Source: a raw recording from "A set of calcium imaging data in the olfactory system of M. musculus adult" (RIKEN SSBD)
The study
In vivo two-photon GCaMP imaging of the adult mouse olfactory system, from sensory neurons to mitral/tufted cells, comparing activity during nasal airflow (natural breathing, artificial sniffing or continuous flow) and during odors at several dilutions.

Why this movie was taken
It is one trial of a series giving benzaldehyde or valeraldehyde under periodic or continuous airflow. Here the labels indicate benzaldehyde 1:100 with continuous flow in place of sniff pulses; the odor itself may be pulsed. Filmed are olfactory bulb mitral/tufted cells, inferred to be dendrites in glomeruli; GCaMP variant not recorded. Both panels show the same 509 x 24 µm strip (0.66 µm per pixel, enlarged 3x). Top: fluorescence in gray, lightly smoothed. Bottom: dF/F against the mean of 47-52 s, 4 µm blur: black no change, red +30%, yellow +80%, white +150% or more, blue -25%, cyan -50%. 207 frames, 0.106 s apart, each the mean of 3 scans, cover 47.0-68.8 s of a 76 s recording. Stimulus times are not recorded; onset near 54 s is inferred from other sampled trials. No motion or bleaching correction. It was not chosen for its content and may be uneventful.

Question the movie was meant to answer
Does fluorescence in this strip change around odor delivery under continuous airflow, and if so where and when?

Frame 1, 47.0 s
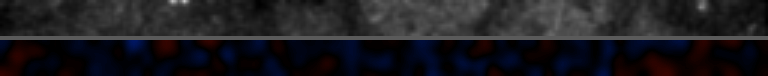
Mitral and tufted cells, the output neurons of the olfactory bulb, are being watched at rest before the presumed odor onset. The strip probably cuts through their apical dendritic tufts: two broad patches of brighter GCaMP neuropil, each roughly 60-85 µm across and separated by a dimmer gap, fit the size of mouse glomeruli. Each glomerulus normally collects axons from sensory neurons expressing one odorant receptor. Their glutamate depolarizes the tufts and calcium enters, while periglomerular and granule cells limit the output by inhibition.

In other work, many sensory neurons also respond to the mechanical force of airflow, so each sniff imposes a rhythm on the bulb. Steady flow removes those pulses, letting the trial ask which glomeruli respond to benzaldehyde, by excitation or suppression, without them.

For now no glomerulus stands out. The dF/F map holds only small, scattered rises and falls that do not follow the neuropil patches, as expected from photon noise, perhaps with some spontaneous activity. Because this period supplies the baseline, any steady firing driven by the flow is already subtracted, so a flat map does not mean silent cells. The few compact bright spots could be dendrites, somata or autofluorescence.

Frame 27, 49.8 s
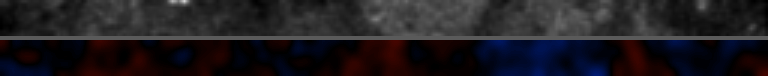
The mitral and tufted cell tufts are fluctuating at rest, and the fluctuation now looks organized by glomerulus, which revises my earlier reading of the map as mostly photon noise. The more strongly labelled glomerulus near the middle of the strip dipped by about 7% at 47.4 s and rose briefly, by about 5%, at 48.4-48.5 s and again at 48.8 s. At 49.8 s its neighbour across the dim gap is about 5% down over nearly its whole width, while the first is near or just above baseline.

Photon noise should not fill one glomerulus and stop near its border, yet here the two halves of the middle glomerulus rise and fall together while its neighbour follows a course of its own. A shift of the whole tissue should not favour one glomerulus at a time, though local movement remains possible. Probably the tufts share spontaneous sensory input; in other work, gap junctions and glutamate spillover also synchronize sister cells.

These swings are small, mostly last only 0.1-0.3 s, and precede the presumed odor. They set the bar: a benzaldehyde response must be larger or last longer.

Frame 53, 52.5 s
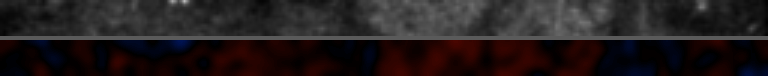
The mitral and tufted cell tufts are still fluctuating around rest, with no sustained response. The second glomerulus recovered from its dip within a few tenths of a second, rose slightly at 51.4-51.6 s, fell again by about 4% at 52.1 s and is now weakly up. The middle glomerulus makes the largest swings: it drops about 9% at 50.9 s, is slightly above baseline at 51.3 s, and drops about 8% at 52.0 s over its whole width. Its two halves move together but its neighbour mostly does not follow, so each glomerulus seems to have its own spontaneous drive.

At 52.5 s both are about 4% up, along with the gap between them and part of the dimmer neuropil beside the middle glomerulus. Input shared across glomeruli could do this, but so could a small shift in depth. A thin process beyond the second glomerulus also swung from below to above baseline between about 50.5 and 51.1 s, through either its own calcium or slight movement.

The present rise is weak, has not yet lasted, and precedes the presumed onset, so it cannot be credited to benzaldehyde.

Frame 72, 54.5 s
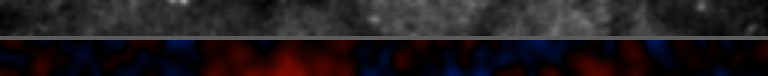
A patch of mitral/tufted dendrites in the dimmer neuropil beside the middle glomerulus has probably begun to respond. It sat near or slightly below baseline at 54.2 s, then by 54.5 s calcium rose across roughly 100 µm, by about 5-10% on average and up to about 15% at the strip's edge, so its source may lie partly outside the strip.

The two brighter glomeruli show no matching rise, which argues against a shift of the whole tissue. The timing fits the presumed benzaldehyde onset: receptor axons releasing glutamate onto one glomerulus's tufts would give such a fast, local rise. Its dim resting fluorescence could mean low resting calcium or little GCaMP.

The weak rise shared by both brighter glomeruli at 52.5 s did not last: the second was below baseline by 52.8 s, while the middle one flickered up and down by 3-7%. At 53.8 s both dipped together, the middle one by about 7%, before returning to rest. The new signal must persist to count as an odor response.

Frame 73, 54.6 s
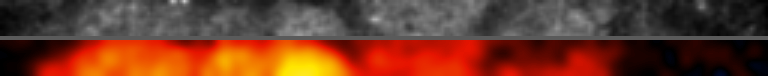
The mitral and tufted cell tufts are now strongly excited across most of the strip, almost certainly by benzaldehyde reaching the nose. Within about 0.1 s, the patch that began rising at 54.5 s reached roughly +80% at its peak beside the middle glomerulus. The dim neuropil farther out went from near baseline to about +50%. The middle glomerulus rose by roughly 30-40% and its neighbour less, so both were late rather than unresponsive.

The rounded patches emerging in the dim neuropil, about 50-80 µm across, are probably glomeruli whose tufts had low resting calcium. I was therefore too narrow in proposing a single responding glomerulus. A concentrated odor can activate many receptor types, giving near-synchronous glutamate release onto many tufts; short differences in delay could reflect receptor sensitivity.

Both ends of the strip stay near baseline and the compact bright spots have not moved, which argues against a brightness artefact or tissue shift. Scattered out-of-focus signal may contribute to the weaker rises.

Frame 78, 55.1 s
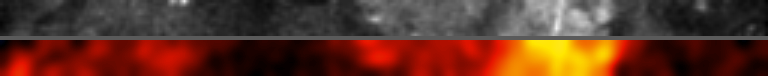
The glomeruli are firing brief, staggered bursts rather than one shared response, and most are already subsiding. The first patch to respond peaked at 54.6 s, fell from 54.7 s and was near baseline by 55.1 s. Meanwhile the outer dim patch and the middle glomerulus climbed to about +80% or more at 54.7 s, then declined. The second glomerulus, weakest of these at 54.6 s, reached about +150% at 54.8-54.9 s and is still near +70%. Both strip ends, which I had called unresponsive, rose weakly and later.

Different receptor sensitivities could set this order, but so could the local circuit. The rapid decline probably reflects a brief odor pulse, feedback inhibition or both; GCaMP's own decay means spiking may have stopped earlier. Rounded profiles about 10 µm wide at the second glomerulus's border brightened with it, so they may be external tufted cell somata or thick dendrites, while a thin process inside it, probably a dendrite, stays bright.

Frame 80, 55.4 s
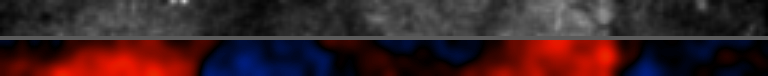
The glomeruli are diverging after their first burst: one slips below rest while another may be firing again. The first patch to respond, beside the middle glomerulus, crosses its pre-odor level by 55.3 s and is about 5% down at 55.4 s, reaching about -10% in its deeper part. The step is small, but GCaMP decay alone should stop at baseline, so its tufts probably had some resting activity, perhaps driven by the flow, that is now being lost. Periglomerular or granule-cell inhibition could silence them, or their sensory axons may release less glutamate. A small depth shift could contribute, but its neighbours do not dim together.

The outer dim patch had nearly settled at 55.3 s, then climbs to about +20-30% within 0.1 s. This could be a second burst, from another odor pulse, rhythmic external tufted cell firing or release from inhibition; a single frame cannot yet establish it.

The second glomerulus drops from about +65% at 55.1 s to about +20% now, fast enough to suggest its firing has largely stopped. The middle one is near baseline.

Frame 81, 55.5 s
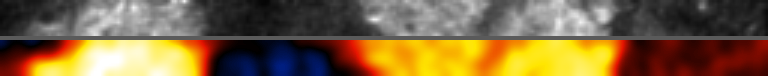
The glomeruli fire a second burst, about 0.8 s after the first, but with a different set of participants. The outer dim patch's rise at 55.4 s is now confirmed: within 0.1 s its tufts climb from about +20% to about +130%, above their first peak. The middle glomerulus jumps from baseline to about +70%, and the second rebounds from about +20% to about +85%, so its silence was only a pause.

The patch that led the first burst does not join in. It hovers at or a few percent below baseline between these active neighbours. Scattered light from them would raise its signal, so its own tufts have probably lost activity. Local or lateral inhibition may outweigh its input, or its sensory axons may have adapted or been presynaptically inhibited.

A burst in several glomeruli at once suggests a common drive: another odor pulse, residual breathing or a rhythm of the bulb's own circuit. Two bursts cannot distinguish these, but steady flow clearly has not made the output steady.

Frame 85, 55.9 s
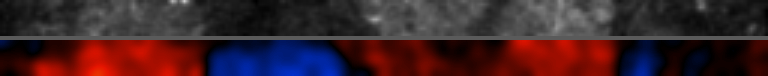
The second burst ends almost as abruptly as it began, while the first-responding glomerulus sinks further. The outer patch is already near its peak at 55.5 s. The middle glomerulus (about +90%) and the second (about +120%) peak at 55.6 s, so the second glomerulus again lags, though less than in the first burst. All three then fall together, to about +10 to 25% by 55.9 s. Losing most of the signal in 0.3 s suggests that firing largely stopped around 55.6 s, leaving calcium clearance and GCaMP decay. Feedback inhibition or a pulsed drive could end it.

The first-responding glomerulus is now about 10-15% below baseline across roughly 85 µm. Its suppression outlasts its neighbours' burst, so it probably reflects sustained inhibition or lost sensory drive. Its apparent spread toward the middle glomerulus may come partly from fading scattered light.

Beyond the second glomerulus, tissue rises to about +30% at 55.6 s; a 25 µm patch then dips below baseline, weak but seen twice.

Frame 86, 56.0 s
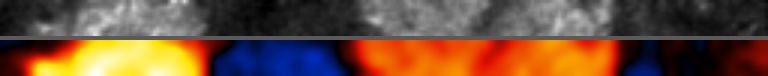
Three glomeruli have entered a third burst, only about half a second after the second began and before the previous calcium rise had fully cleared. Within 0.1 s the outer patch's tufts climb from about +25% to above +100%, and the middle and second glomeruli go from about +10-20% to around +50%, a rise that fills both and weakens at the gap between them. The outer patch is clearly ahead, while the second glomerulus now keeps pace with the middle one.

The interval has shortened from about 0.8 s to just under 0.6 s. The first burst was the unusual one, since its peak was broader and more staggered, so the drive may still be regular. Two intervals cannot separate paced odor pulses from residual breathing or bursting within the bulb's circuit, such as external tufted cells recovering from inhibition.

The first-responding glomerulus stays roughly 10-15% below baseline, so it has now missed two successive bursts. The small patch beyond the second glomerulus also remains weakly depressed, making noise a less likely explanation there.

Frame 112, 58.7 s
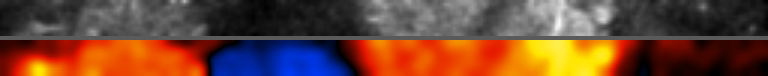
The excited glomeruli keep bursting in step every 0.60 s, while the first responder takes no part. After the burst that peaks at 56.1 s, further ones peak at about 56.7, 57.3, 57.9 and 58.5 s. They are nearly equal: about +130-138% in the outer patch, +90-96% in the middle glomerulus and +127-134% in the second. Between them the outer and middle tufts fall to about +15-25% and the second to about +30-45%. At 58.7 s all three are in the falling phase of the latest burst.

So steady a beat in separate glomeruli points to one external pacemaker. Its period equals the artificial sniff used elsewhere in this series, and the tufts showed no such rhythm under the flow before the odor, so pulsed delivery of benzaldehyde is the best candidate. Residual breathing should have paced the resting tufts too.

The outer patch rises about 0.05 s before the second glomerulus and falls sooner, so their phases differ slightly.

The first responder deepens slowly to about -15%, with a core near -20%. It lifts by several percent at each burst, most in the half nearer the outer patch, either from scattered light or from a weak remaining response. Tissue beyond the second glomerulus brightens by about 20-30% with every burst, perhaps partly from scattered light.

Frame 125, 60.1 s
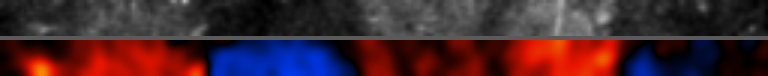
The excited glomeruli keep a fast, regular rhythm. Mitral/tufted calcium peaks together at about 59.1 and 59.7 s and falls between bursts at 59.0, 59.5 and 60.1 s. At each peak the outer and second glomeruli reach about +125-130% and the middle one about +90%, as in earlier bursts, so about 5 s into the response the tufts show little adaptation. Bursts 0.60 s apart, shared by separate glomeruli, favour a common pulsed drive, most simply pulses of odor, over independent local oscillators. The outer patch is already about +45% at 59.0 s while the middle one is down to about +20%, because it starts the next rise slightly earlier.

The first responder stays below baseline through every burst, now for nearly 5 s. It is about 12% down in the half nearer the outer patch and 18% in the other between bursts, easing to about -5% and -15% at the peaks. Neighbours' scattered light or a weak residual response could produce that ripple.

Tissue beyond the second glomerulus again rises to about +25-30% at both peaks. Its nearest patch dips below baseline in the troughs, suggesting weak suppression that the bursts mask or interrupt.

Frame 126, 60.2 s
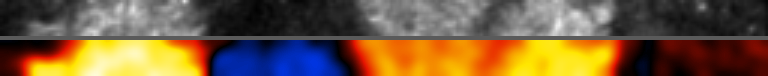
The excited glomeruli launch another burst on schedule, about 0.5 s after the 59.7 s peak, which strengthens the case for a shared, regular drive. Within 0.1 s, mitral/tufted calcium climbs from about +20-35% to above +100% in the outer patch, from about +10% to about +60% in the middle glomerulus, and from about +30-40% to +80% in the second. Each glomerulus brightens almost throughout, as expected if sister cells' tufts receive sensory glutamate together. The outer patch is again furthest along, consistent with its earlier phase, though a stronger response would look the same.

The first responder stays about 15% below baseline, receding only slightly at its edges, so this volley does not overcome its inhibition or lost drive. The small patch beyond the second glomerulus returns nearly to baseline, again masked or interrupted by the burst.

The thin process inside the second glomerulus brightens with the surrounding tufts, so it no longer stands out in relative change. This fits a dendrite of the same glomerulus sharing their volley.

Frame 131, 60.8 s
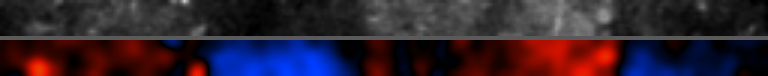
The excited glomeruli complete another burst, then quiet more fully than in recent troughs. The outer and second glomeruli reach about +125% and the middle one about +85-90% at 60.3 s. The second holds its level longer at 60.4 s, fitting its later phase. By 60.8 s the middle glomerulus is near baseline, the outer patch slightly above and the second about +20-30%, with no next burst yet, although the tenth began 0.6 s earlier. Firing has probably paused, leaving calcium clearance and GCaMP decay.

Tissue beyond the second glomerulus swings from about +30% at 60.3 s to about 10% below baseline in its nearest 30 µm by 60.8 s, with a fainter dip of 3-5% farther out. Its suppression is therefore broader than the small patch I described; bursts or their scattered light probably mask it. The first responder stays about 15-20% down, spreading slightly as neighbours dim.

The thin process in the second glomerulus stands out at the burst's peak and fades with the tufts afterwards, as a dendrite sharing their calcium would.

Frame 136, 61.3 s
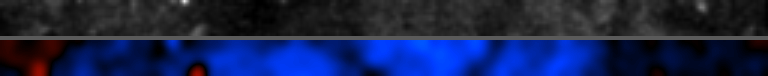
The rhythm stops, and the glomeruli that had been bursting sink below their pre-odor level. The burst due at 60.9 s does not come, and none follows within 1 s of the 60.3 s peak. The middle glomerulus crosses baseline by 60.9 s and reaches about -25% by 61.3 s. The second follows roughly 0.1 s later, to about -20%, and most of the outer patch slips to around -10%. Because GCaMP decay alone should end at baseline, these tufts have probably lost resting activity as well.

The odor pulses have probably ended, after ten beats. They may leave lingering periglomerular and granule-cell inhibition, spike-driven afterhyperpolarization or adapted sensory axons that respond less to the flow. Bleaching is unlikely to act this fast, though slight movement may contribute.

The first responder stays about 20% down, so its suppression is no longer unique, only earlier. Tissue beyond the second glomerulus recovers toward baseline by 61.3 s, so its own suppression seems to lift as its neighbours' begins.

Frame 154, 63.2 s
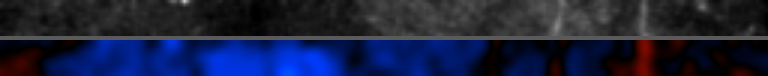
The mitral and tufted tufts are leaving their post-burst suppression one glomerulus at a time, with no new burst. The second glomerulus, which sank last of the two labelled ones, recovers first: it stays about 20% below baseline until 61.9 s, halves that by 62.2 s and is near rest by 63.2 s. The middle glomerulus stays near -25% until 62.2 s, then climbs to about -10% by 62.9 s. The slow return probably reflects fading inhibition or afterhyperpolarization, or recovering sensory drive, which restores resting activity.

The first responder stays about 20% down and the outer patch about 10-15%, so recovery does not simply follow burst strength. Four missed beats in nearly 3 s support the end of the odor pulses.

Thin processes reappear beyond the second glomerulus at 61.6 s and within it at 62.2 s. The inner one recovers with the tufts around it and so is probably a dendrite regaining resting calcium. The outer one rises slightly above its pre-odor level. The same happens in a repeat trial, which makes chance movement a weaker explanation, though a depth shift tied to the stimulus remains possible.

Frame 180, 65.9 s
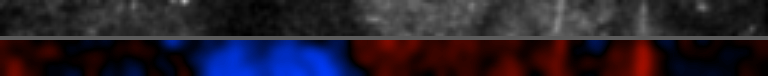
The bursting glomeruli regain their resting activity, leaving the first responder as the one glomerular region still deeply suppressed. The outer patch fades gradually from about -10% to near baseline by 65.5 s. The middle glomerulus reaches baseline at 64.1 s, dips by about 6% at 64.3-64.5 s and is about 7% up at 65.6-65.9 s, with the second also slightly up. That last rise is no larger than the pre-odor swings, so it is not yet a rebound.

The first responder stays 15-20% down over nearly 100 µm, now more than 10 s after it fell and over 5 s after the last burst. Its neighbours' return argues against general bleaching or a whole-field shift. Because it outlasts their firing, its suppression no longer needs ongoing lateral inhibition; long-lasting local inhibition, afterhyperpolarization or adapted sensory axons are likelier. In other work, suppressed mitral/tufted calcium usually went with reduced glutamate input to the same glomerulus (PMC8059884), which favours lost sensory drive. A faint division into two lobes suggests it may contain two glomeruli.

The two thin processes settle about 7-10% above baseline, as they also do in a repeat trial, so raised resting calcium in these dendrites is at least as likely as a lasting displacement.

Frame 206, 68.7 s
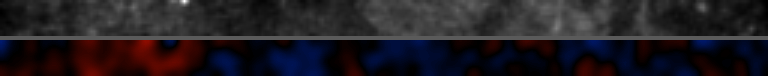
The first responder finally begins to leave its suppression, about 13 s after it fell below baseline and 8 s after the last burst. Its lobe nearer the outer patch starts easing from about -16% at about 67.4 s, while the lobe beside the middle glomerulus holds near -20% until about 67.7 s. By 68.4 s they are at about -6% and -13%, and both are within about 5% of baseline at 68.7 s. The nearer lobe reaches half recovery about 0.3 s before the other, weak support for two glomeruli. Resting activity is probably returning as inhibition, afterhyperpolarization or sensory adaptation fades.

The recovery builds steadily over more than a second and occurs at a similar time in a repeat trial, so a sudden depth shift is not needed to explain it. The middle glomerulus stayed about 6% up from 65.6 to 68.0 s, longer than any pre-odor swing, before fading. That may be a weak rebound, but it was smaller in the repeat.

The strip therefore did respond under continuous flow: repeated bursts in some glomeruli, and brief excitation then long suppression in another. Stimulus and breathing records are missing, but ten beats 0.60 s apart, absent before and after, point to pulsed odor.

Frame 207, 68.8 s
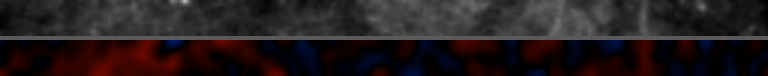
The first responder has now come back almost to its pre-odor level, ending about 13 s of suppression. Over the last 0.1 s, its lobe nearer the outer patch goes from about 2% down to about 3% up, and the lobe beside the middle glomerulus from about 5% down to near baseline, with only faint, patchy dimming left. The order seen earlier therefore holds, adding modest support for two glomeruli with separate recoveries, though scattered light from the outer patch, still about +8%, could favour the nearer lobe.

The middle glomerulus is also back around baseline, so its dip at 68.6-68.7 s was only flicker, and it did not carry the first responder down with it.

Sensory drive or resting firing is probably returning as inhibition or adaptation fades. The last step alone is little larger than a pre-odor swing, but it completes a climb of about 20% over more than a second. The movie ends here, so whether recovery holds is unknown.

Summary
Sensory axons carrying the same odorant receptor converge on a glomerulus and excite mitral/tufted tufts with glutamate, while local interneurons inhibit them. The strip probably crosses several such glomeruli.

From 47.0 to 54.4 s the tufts showed only small, brief calcium swings, largest in the middle glomerulus and mostly independent of its neighbour. At 54.5 s a dim patch beside the middle glomerulus responded first, peaking near +80% in its core at 54.6 s. The outer patch, middle glomerulus and second glomerulus followed by 54.9 s. The first responder then fell below baseline by 55.3 s and sank gradually to about 15-20% down. The other three burst ten times in all, the second burst about 0.8 s after the first and the rest every 0.60 s, until 60.3 s. Repeated peaks held at about +120 to 140% in the outer and second glomeruli and +85 to 95% in the middle one.

Bursting then stopped, and by 61.3 s these glomeruli had also sunk below baseline. The second recovered by about 63-64 s, the middle one by about 64 s and the outer patch by 65.5 s. The first responder began to recover at about 67.4 s and was back by 68.8 s. Lost sensory drive, sustained inhibition or afterhyperpolarization could explain the suppression.

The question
The movie answers this largely. Whether, where and when fluorescence changes is clear: it starts at 54.5 s, far exceeds the pre-odor swings (47.0 s) and differs by glomerulus. At 55.1 s the second glomerulus still holds its first burst as the others decline. At 56.0 s three glomeruli are excited while the first responder between them is suppressed. At 61.3 s suppression is widespread, and by 68.8 s the strip is near baseline.

A repeat trial with the same odor and flow shows the same sequence, including ten bursts. Valeraldehyde under continuous flow instead makes the first-responder region burst repeatedly at about 0.6 s intervals, so the pattern depends on the odor. Attribution to benzaldehyde is therefore well supported, although stimulus times are missing and there was no odor-free trial to compare. The 0.60 s period matches the artificial sniff in the periodic-flow trials and is absent here before the odor, so the bursts most likely follow odor pulses.

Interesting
1. One glomerulus fires first, then stays suppressed for about 13 s, some 8 s beyond its neighbours' last burst. The repeat trial agrees, but the cause is open. Elsewhere, suppressed mitral/tufted calcium usually accompanies reduced glutamate input (PMC8059884). Under periodic flow this region follows each sniff at rest and benzaldehyde suppresses it more deeply, so the odor may cut its airflow-driven input. Image sensory-axon calcium or glutamate there, lower the concentration and block GABA receptors.

2. Separate glomeruli burst every 0.60 s despite continuous flow, with little loss of strength and the outer patch about 0.05 s ahead of the second glomerulus. Pulsed odor is the likely clock. Record the odor valve and breathing, then change the pulse interval: bursts that follow it would confirm this, and a fixed rhythm would implicate the bulb's circuit.

3. The first responder has two faint lobes, and the one nearer the outer patch recovers about 0.3 s earlier here and about 0.1 s earlier in the repeat. These could be two glomeruli. Confidence is low, because the difference is small and scattered light could bias it. Map the borders with a z-stack and labelled sensory axons, then check whether the order repeats across more trials and odors.

